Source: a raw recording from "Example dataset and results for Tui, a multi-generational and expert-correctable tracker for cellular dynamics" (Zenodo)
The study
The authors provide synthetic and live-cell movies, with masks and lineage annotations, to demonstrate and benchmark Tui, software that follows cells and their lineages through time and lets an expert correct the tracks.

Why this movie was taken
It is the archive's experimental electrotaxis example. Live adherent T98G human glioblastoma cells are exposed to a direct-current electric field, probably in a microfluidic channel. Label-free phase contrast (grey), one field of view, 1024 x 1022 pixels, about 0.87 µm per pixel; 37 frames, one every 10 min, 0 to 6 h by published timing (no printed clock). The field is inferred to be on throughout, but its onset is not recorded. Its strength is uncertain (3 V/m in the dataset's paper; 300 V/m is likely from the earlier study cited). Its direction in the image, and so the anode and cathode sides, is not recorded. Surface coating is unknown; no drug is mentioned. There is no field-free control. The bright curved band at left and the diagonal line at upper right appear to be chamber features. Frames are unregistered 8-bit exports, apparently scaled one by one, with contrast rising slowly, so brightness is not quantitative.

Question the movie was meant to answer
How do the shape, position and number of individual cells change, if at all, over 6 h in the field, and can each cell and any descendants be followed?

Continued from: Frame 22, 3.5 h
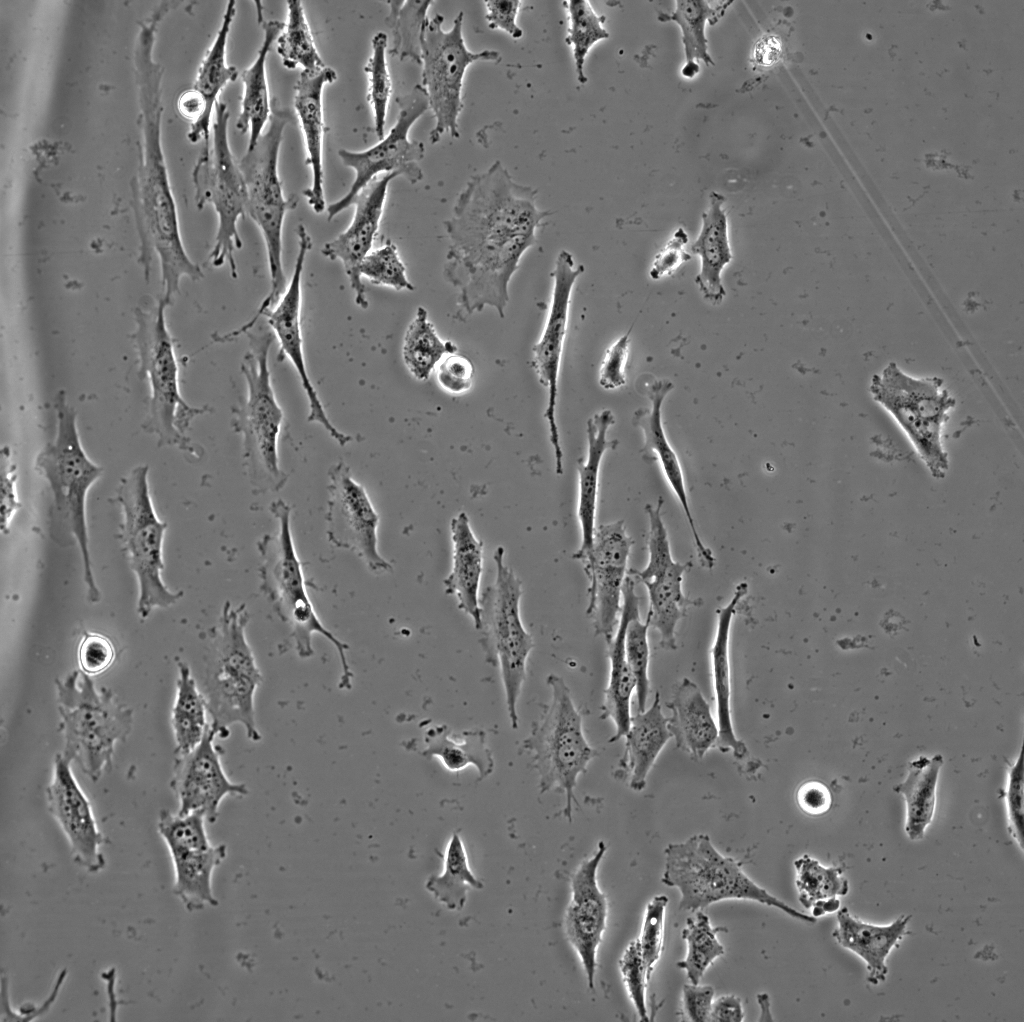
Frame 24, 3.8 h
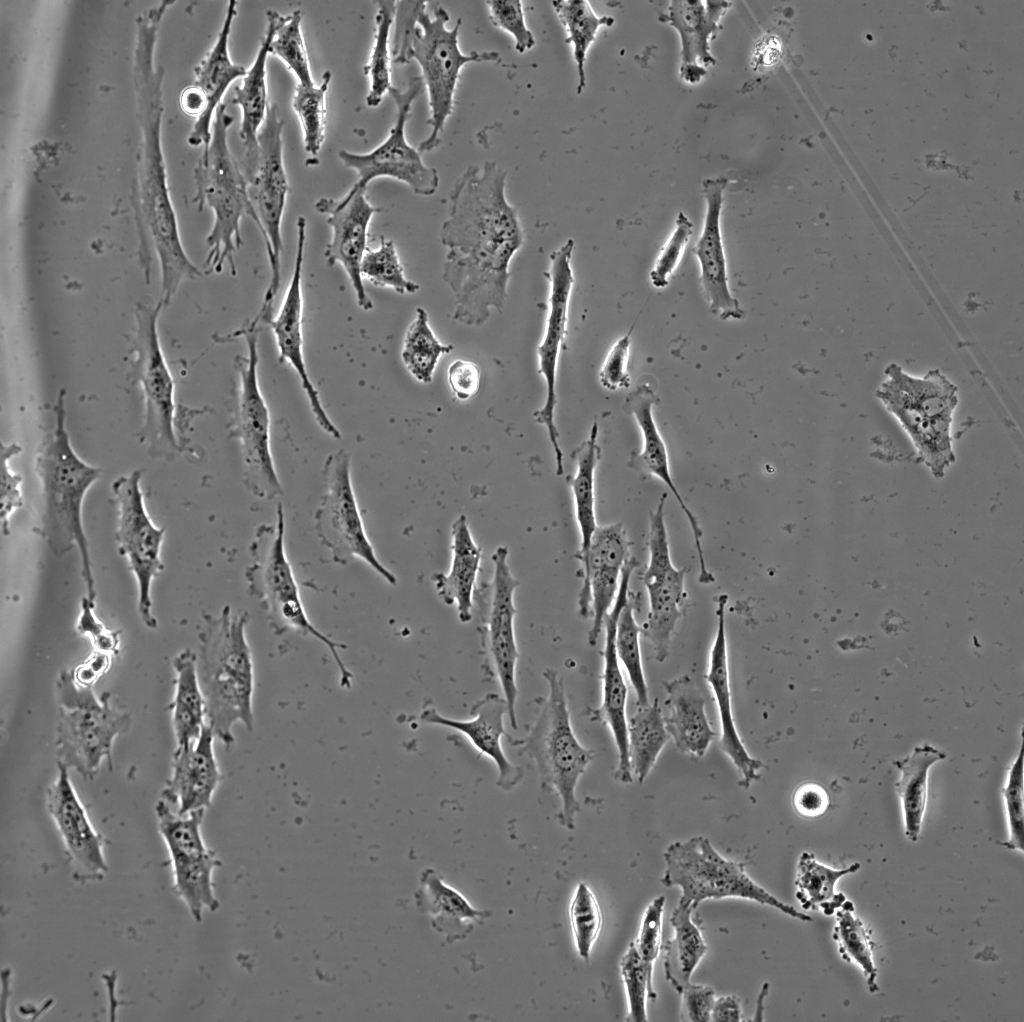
Division continues alongside the edgeward bias. The round edge cell cleaved by 3.7 h, confirming mitosis, and its daughters already bleb and respread, one toward the chamber edge cell above and the other over the flat cell below. The lower-centre spindle drew in both tips and is now a refractile lens with dark bars across its middle. This is probably a metaphase plate or early chromosome separation, with the mitotic axis along the old cell axis. The lower-right round cell still has not cleaved, about an hour after contracting, so delayed or failed mitosis is possible.

The large flat cell near the centre pulled in its outer margin while its edge-facing lamella stayed broad. A smaller cell below it lengthened into a crescent with the same polarity. In contrast, the upper daughter of the third division spreads a lamella away from the edge, trailing a long arm edgeward, so a newborn cell can first polarize against the majority. Rear retraction therefore remains widespread but not uniform, and the field's role stays unproven. The central cell keeps alternating between blebbing and a compact refractile sphere.

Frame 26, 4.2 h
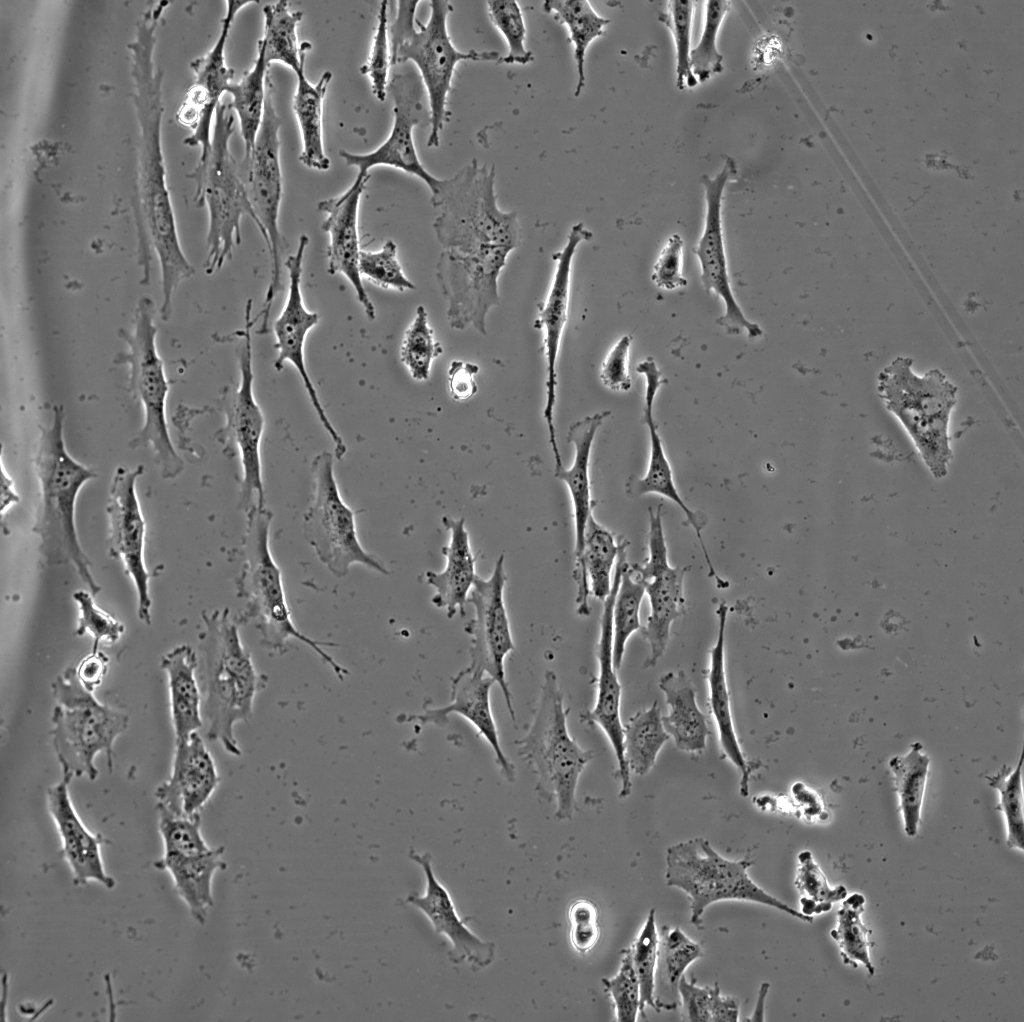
Two more mitoses finish in this interval, and a third rounded cell abruptly changes shape. The small upper-left round cell cleaved by 4.0 h. The lower-centre lens shortened and rounded, then cleaved by 4.2 h, with a dark bar, probably segregated chromosomes, in each daughter. Its daughters lie along the mother's long axis. The lower-right cell stayed a smooth sphere through 4.0 h, over an hour after contracting, then within 10 min stretched out into refractile bodies capped by dark blebs. Late cleavage into blebbing daughters and death after prolonged arrest would look alike at this moment; respreading would favour division.

The upper daughter of the third division has reversed: it lost its outward lamella by 4.0 h, straightened that margin and now spreads edgeward around its former tail. Such repolarization strengthens a shared cue, though not specifically the field.

The edge-cell daughters remain joined by a fine strand; the upper flattens while the lower stays round. The second pair's last faint thread, still visible at 3.8 h, has almost gone about 2 h after that cell cleaved, consistent with late abscission of the bridge.

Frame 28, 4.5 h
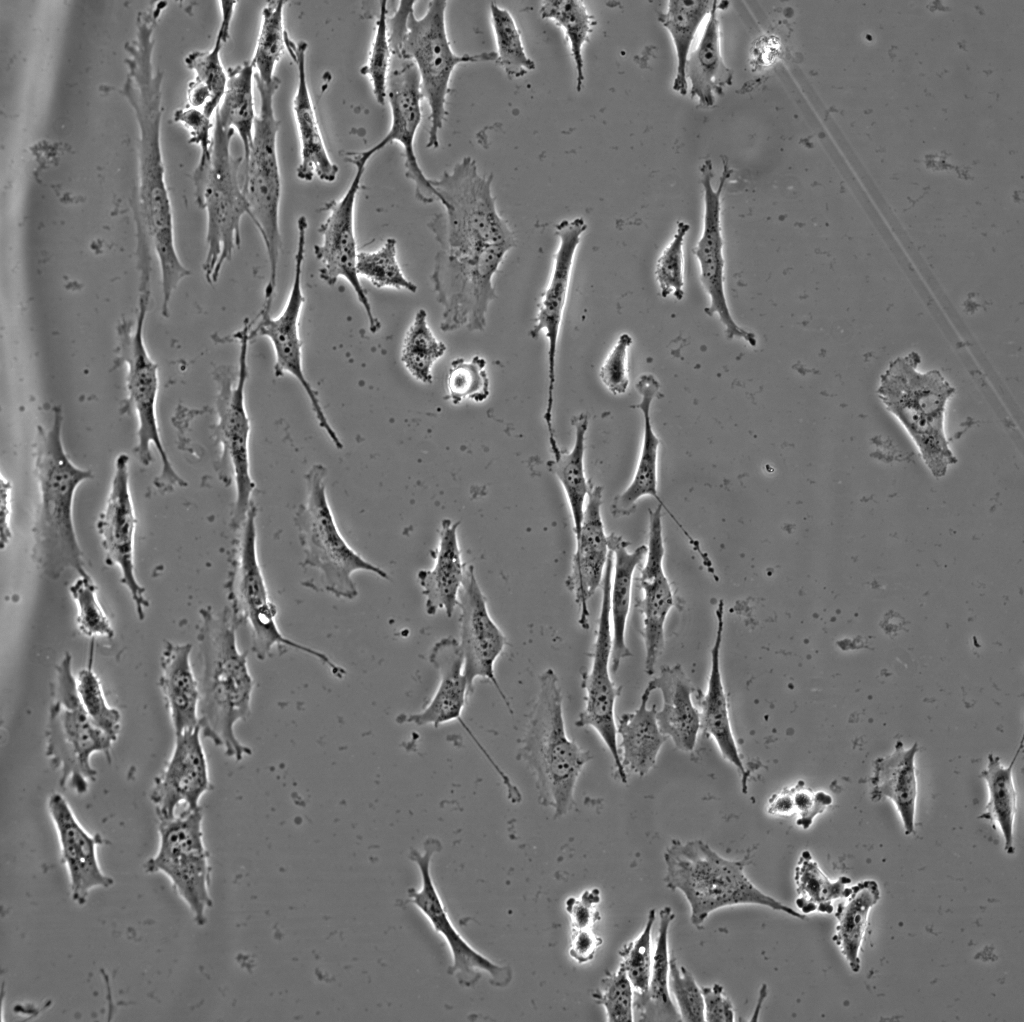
Edgeward protrusion is now paired with visibly slow release at the rear. The third pair's upper daughter has enlarged its lamella on the edgeward side while its outward arm thinned into a taut thread with an anchored tip. A longer-tailed cell above it likewise drew its tail into a beaded filament. Membrane and cytoplasm probably moved forward faster than the rear adhesions released. The central crescent and the small cell at far lower right also broadened toward the edge. This persistence supports a shared cue, though not specifically the field.

Post-mitotic recovery continues. The lower edge-cell daughter blebbed and flattened by 4.3 h, then elongated, still joined to its sister by a stretched, probably intercellular, bridge. The lower-centre and upper-left pairs are at the blebbing stage.

The lower-right cell has resolved since 4.3 h into two dark-cored, blebbing bodies side by side, so cleavage after an unusually long rounding now looks likelier than death. The central cell, after two hours of blebbing, is growing a lobed skirt around its refractile core, the first sign that it may grip the substrate again.

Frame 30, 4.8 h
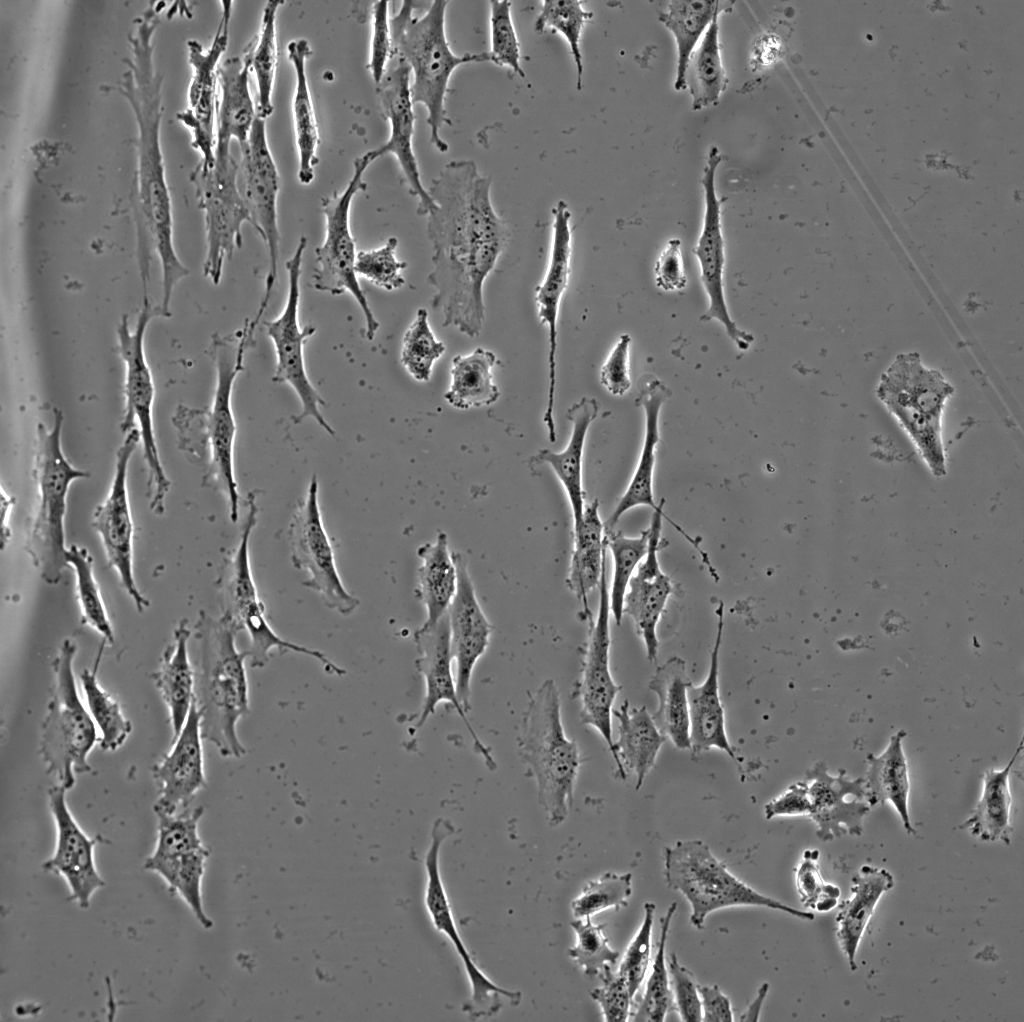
Both cells of doubtful fate are respreading, which argues that they survived. The central cell flattened around a dark, nucleus-like core, with a blebby rim gripping the substrate. It remains a single cell, so mitotic slippage (exit without proper division) or recovery from injury could explain it. The two dark-cored bodies at lower right have flattened unequally: one now has a thin, broad lamella, while the other is compact and elongated beside it. A delayed division is the simplest explanation, though how the nuclei were shared is unclear.

Ordinary daughters recover too: the lower-centre pair flattened after 4.7 h, and the upper-left pair lost its blebs and elongated.

Rear release is catching up. The tail tip of the third pair's upper daughter detached and shortened stepwise as the body became a spindle, while the central crescent lost its outward point. One spindle advanced roughly 15 µm edgeward, its lamella reaching stationary debris. The other beaded tail stays anchored, so adhesion release is cell-specific. At upper right, the small daughter born at 2.0 h has shortened again without rounding; less than 3 h after its birth, this is more likely weak spreading than a new mitosis.

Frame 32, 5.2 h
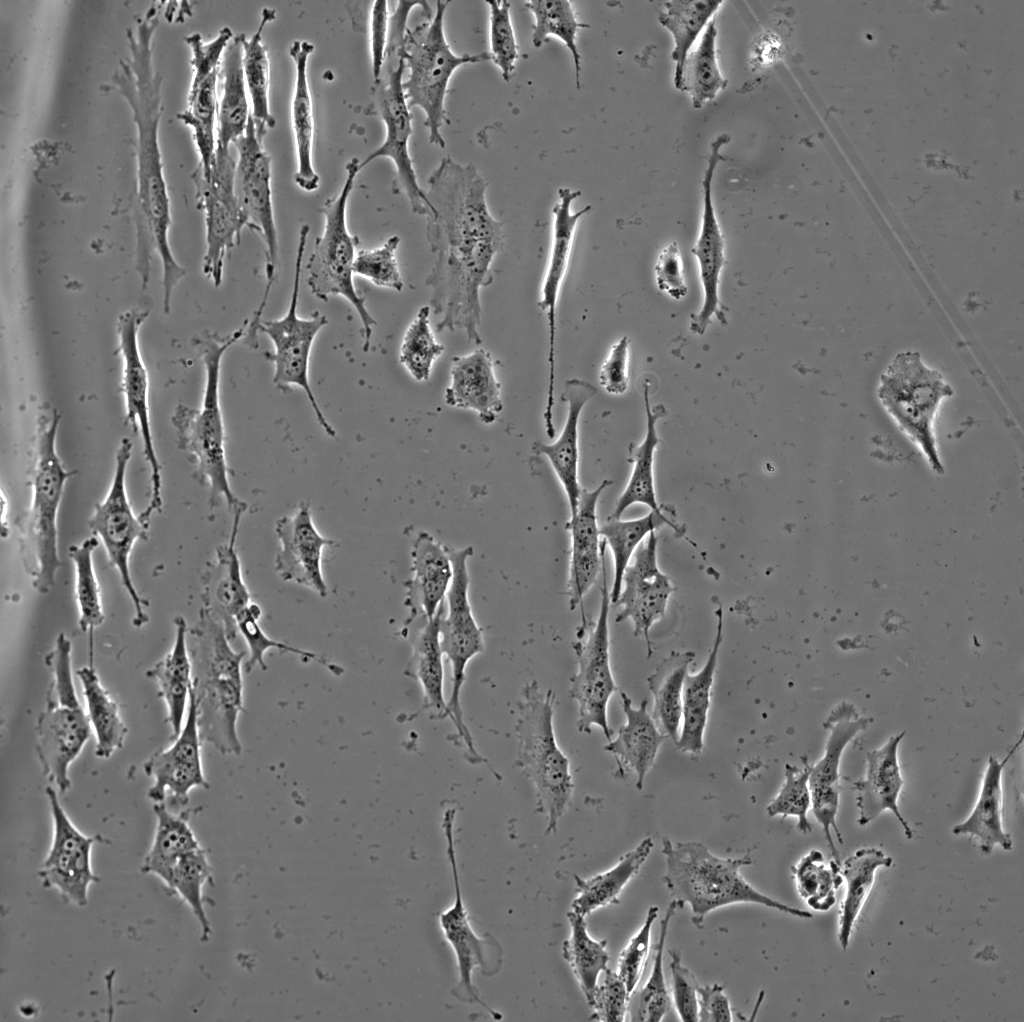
The lower-right pair has now separated into two adherent cells, so this was a delayed division rather than death. The compact daughter became a small angular cell, while the broad one lengthened after 5.0 h into a spindle with a ruffling front; they differ in spread size, but I can't tell how the nuclei were shared. The formerly round central cell is flatter still, and the lower-centre daughters have elongated. Just below the new pair, a knobbly cell has become a tight ball of refractile lobes; such blebbing has been reversible elsewhere here, so it need not mean death.

Rear release continues. The upper-right spindle dropped its lower tip within 10 min and moved edgeward, while the beaded tail thinned into separate beads, probably membrane left on adhesions. The third pair's upper daughter lost its lower point too.

Polarity remains plastic, however: one left-central spindle grew side arms, another shortened into a polygon, and the third pair's lower daughter collapsed its foot and opened a lamella away from the edge, opposite to its sister. Any shared cue therefore biases protrusion without fixing it.

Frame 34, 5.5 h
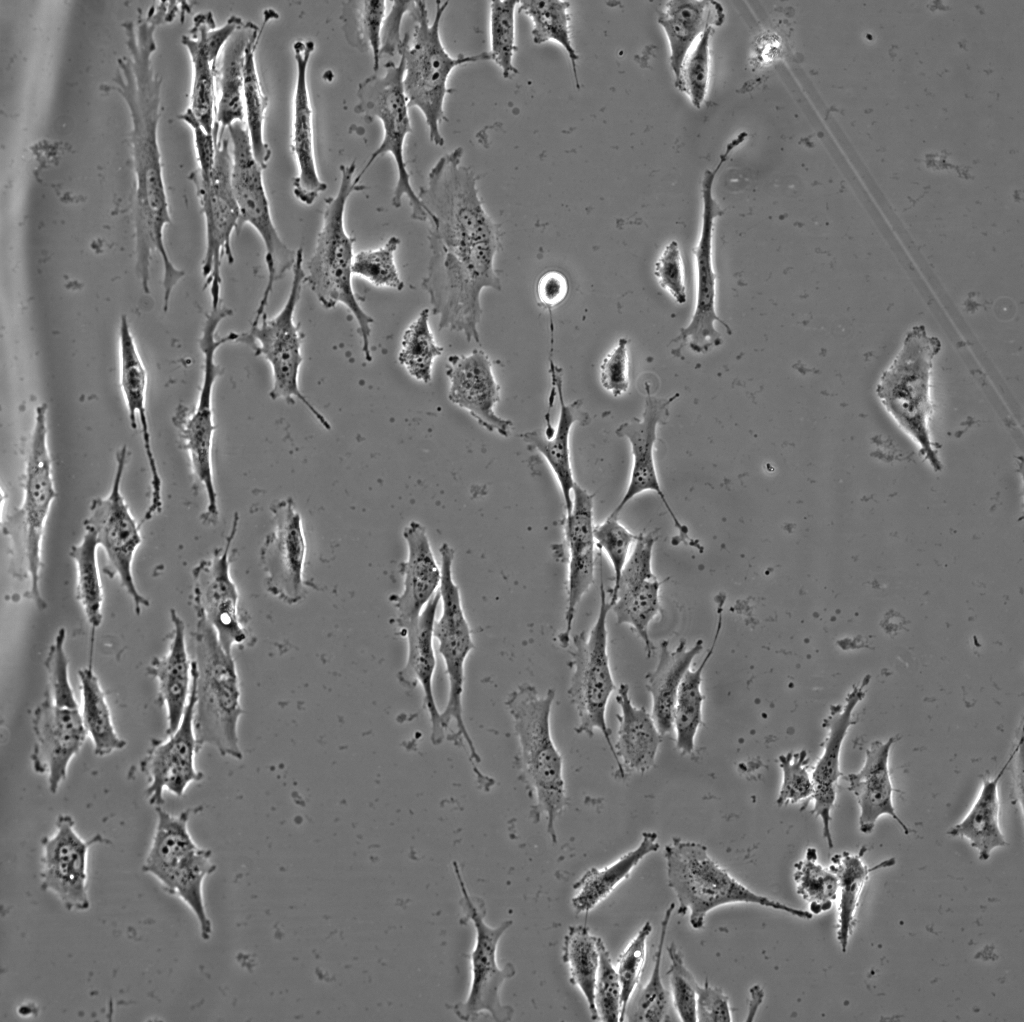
Cells are still letting go of their outward-facing attachments, and one has now rounded up. The cell with the beaded tail collapsed to a teardrop by 5.3 h and is now a smooth, refractile sphere, tethered by the beads still stuck at the old tail tip. So quick a loss of adhesion plus cortical contraction suggests mitotic entry, but detachment or contraction against its stuck rear is possible without a visible plate or cleavage. A left-side spindle has also narrowed and brightened, too early to call.

The tailed cell in the lower-left group reeled in an outward arm of roughly 90 µm within 10 min, so release there was abrupt. The small cell above it built a broad edgeward lamella over a straight, refractile rear, a clear turn toward the shared polarity.

The third pair's lower daughter instead became multipolar and shifted outward, while the multinucleate cell lost a corner and lengthened obliquely. The knobbly ball has reopened and put out projections, which again argues against death, though its neighbour has turned ragged.

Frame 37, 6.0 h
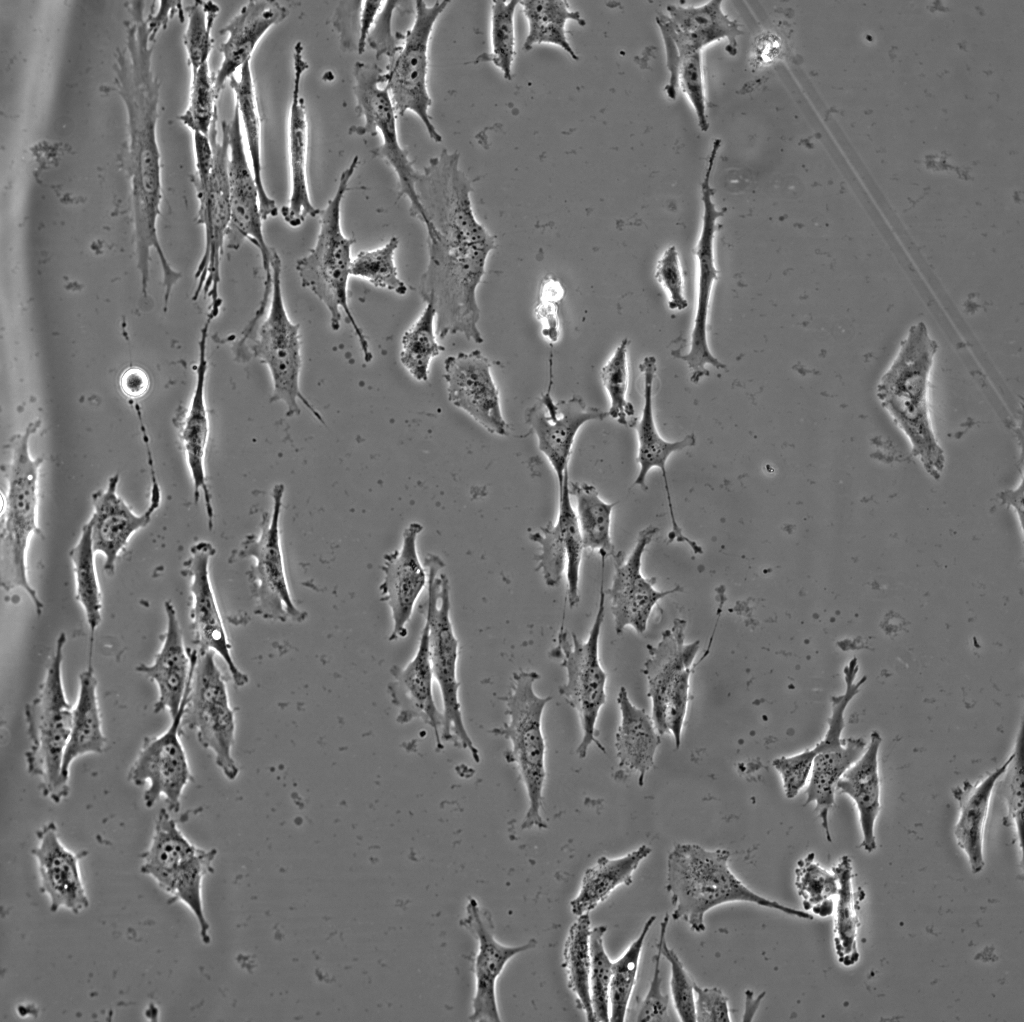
Two cells that shed their adhesions have reached different stages. The tethered sphere lengthened slightly along its tether by 5.8 h, and within 10 min became a string of refractile lobes along that line. Lengthening just before the change, as in earlier divisions, makes cleavage into blebbing daughters the likelier reading, but fragmentation is not excluded. The left-side spindle shortened to a lens by 5.7 h and a sphere by 5.8 h, leaving beaded fibres anchored at its old ends, probably entering mitosis. The edge-cell daughters are still joined by a taut strand more than 2 h after cleavage, so their abscission is slow.

Individual cells still narrow parallel to the chamber edge, although the population's overall alignment has levelled off since about 4.5 h. The far-right triangular cell became a crescent with an edgeward lamella, and the tall upper-right spindle straightened as its upper tip shortened. The third pair's lower daughter, by contrast, keeps an outward arm. At lower right, the small angular cell smoothed, but the ragged cell lost its projections and turned granular, making death likelier.

Overall, polarity became more shared but stayed reversible, across six clear divisions and a seventh, delayed one. Without field direction or a control, electrotaxis remains likely rather than shown.

